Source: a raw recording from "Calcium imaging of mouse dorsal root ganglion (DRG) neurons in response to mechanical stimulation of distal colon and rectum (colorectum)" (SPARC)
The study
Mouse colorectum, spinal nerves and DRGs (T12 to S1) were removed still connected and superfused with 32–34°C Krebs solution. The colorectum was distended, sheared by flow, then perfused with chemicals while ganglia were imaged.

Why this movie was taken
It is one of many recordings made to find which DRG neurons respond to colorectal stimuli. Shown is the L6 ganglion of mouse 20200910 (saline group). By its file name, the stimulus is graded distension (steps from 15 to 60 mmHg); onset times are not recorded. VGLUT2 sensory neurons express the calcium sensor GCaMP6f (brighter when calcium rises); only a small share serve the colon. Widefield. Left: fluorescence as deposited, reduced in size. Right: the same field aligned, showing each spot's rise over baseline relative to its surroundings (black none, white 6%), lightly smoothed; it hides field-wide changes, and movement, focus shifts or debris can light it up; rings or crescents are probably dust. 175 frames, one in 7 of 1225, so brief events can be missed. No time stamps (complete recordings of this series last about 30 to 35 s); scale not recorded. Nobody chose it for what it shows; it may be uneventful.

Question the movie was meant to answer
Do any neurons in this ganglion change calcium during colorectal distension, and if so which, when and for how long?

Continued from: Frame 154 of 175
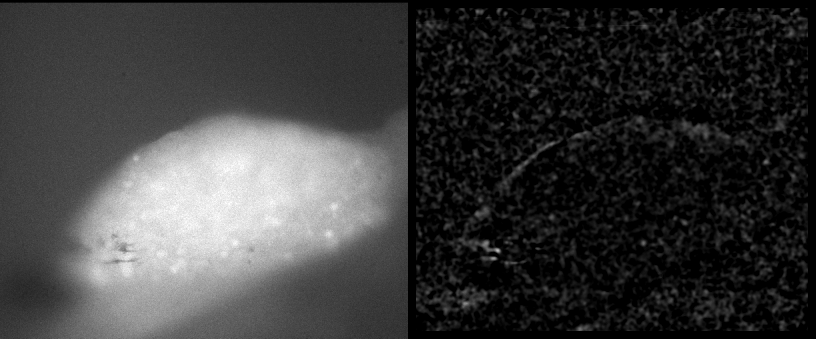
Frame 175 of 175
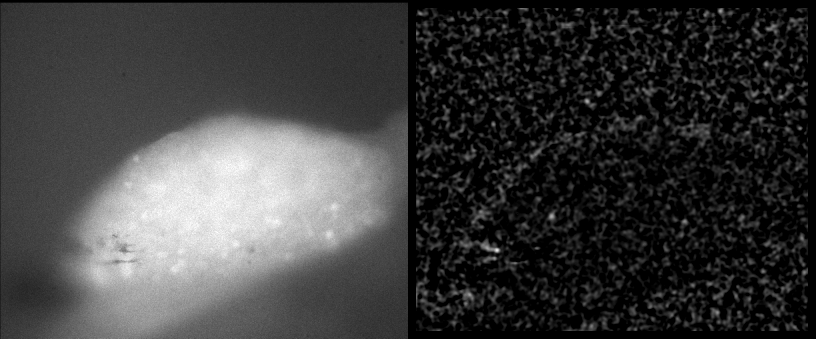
The inner afferent near the debris fires again, with the ganglion still close to its original position. Its soma climbs from a low level to a compact peak within about 0.6 s, stays bright for another 0.4 s, falls to a shoulder that may reflect a few further spikes, and is close to noise about 2.5 s after the peak. The margin and debris signals barely change meanwhile, so motion is an unlikely cause. Spike bursts loading the soma with calcium, which is then cleared, fit this well.

The cell brightens once more over the last three frames. Noise coarsens only in the very last one, so this rise is probably another transient, cut off before its peak can be judged. It puts the last three peaks about 3 s apart, in a period when the tissue shows no new pull. A second soma toward the far end shows a weak, level spot, as it does whenever the tissue lies here, so it is not a responder.

The recording therefore ends with one convincing active neuron, bursting without any visible mechanical step. That makes spontaneous firing or after-discharge likelier than a direct response to a distension step, though pressure was not recorded.

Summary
VGLUT2 sensory neurons in this L6 ganglion carry signals from pelvic and somatic tissue. Spikes from stretched endings can invade their somata and admit calcium, which GCaMP6f reports. Times assume about 0.19 s per frame.

The ganglion started and ended near one position and left it four times, at frames 8–31, 41–64, 73–97 and 106–130. Each excursion lasted about 4.5 s and began about 6 s after the previous one, and each was larger than the last (about 1 : 1.3 : 1.6 : 2.1). This fits four pressure steps; in this preparation 15, 30, 45 and 60 mmHg are applied for 5 s each (PMC6513768). Two other distension recordings of the same ganglion move at nearly the same frames with nearly the same sizes, so the movement is imposed by the stimulus rather than by chance contraction.

Debris-end and far-end lower-flank somata brightened with every excursion, more in the larger ones, but so did the ganglion's margin and debris edges. One inner soma fired brief transients through the recording, peaking near frames 12, 51, 69, 88, 122, 143 and 158, with a rise at the end and weaker events near 110 and 131.

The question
Partly. One neuron clearly changes calcium: the inner soma near the debris, in transients of roughly 1–3 s. It fired in each probable step (2, 10, 16, 17 and 27 s into the recording counts as about 2, 10, 17 and 23 s for the in-step peaks), but with delays from under 1 s to about 3 s, once between steps (13 s), and most strongly after the last (27, 30 and 33 s). It is therefore not shown to be distension-driven. The same cell is also active in another recording of this ganglion, with different delays.

The debris-end and far-end somata held graded signals during the steps, as slowly adapting stretch afferents could. They rose and fell with the displacement, with no clear calcium tail, and in the same steps the lower flank sharpened while the centre blurred. Motion in depth is likelier, though a response, especially in the debris-end soma, is not excluded. The movie identifies no definite colorectal responder.

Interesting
1. The inner neuron fires inside, between and after the steps, most strongly after the last. This could be spontaneous bursting, after-discharge, a response to unloading or input from another organ. I am confident of the transients, not of their cause; those during steps look fainter partly because the cell is blurred. Long unstimulated recordings, repeated steps and lidocaine on the nerve, which has silenced and so revealed spontaneous firing in lumbar DRG (PMC11017743), would separate these.

2. Distension apparently pulls the ganglion in graded, repeatable steps, which could itself excite axons or somata. I am confident of the pattern and fairly confident of its cause. Logged pressure, an empty-gut control and mechanically pinning the ganglion would test this.

3. The flank signals scale with the steps, so they could encode pressure or simply follow displacement; I favour displacement. In the other recordings of this ganglion, focused at different depths, the debris-end soma's neighbour dims with the steps at one depth and brightens at another, as defocus predicts; the debris-end soma itself brightens in all. A calcium-insensitive red reference in the same neurons, volumetric imaging, and distension with spikes blocked by tetrodotoxin plus a Nav1.8 blocker would decide.

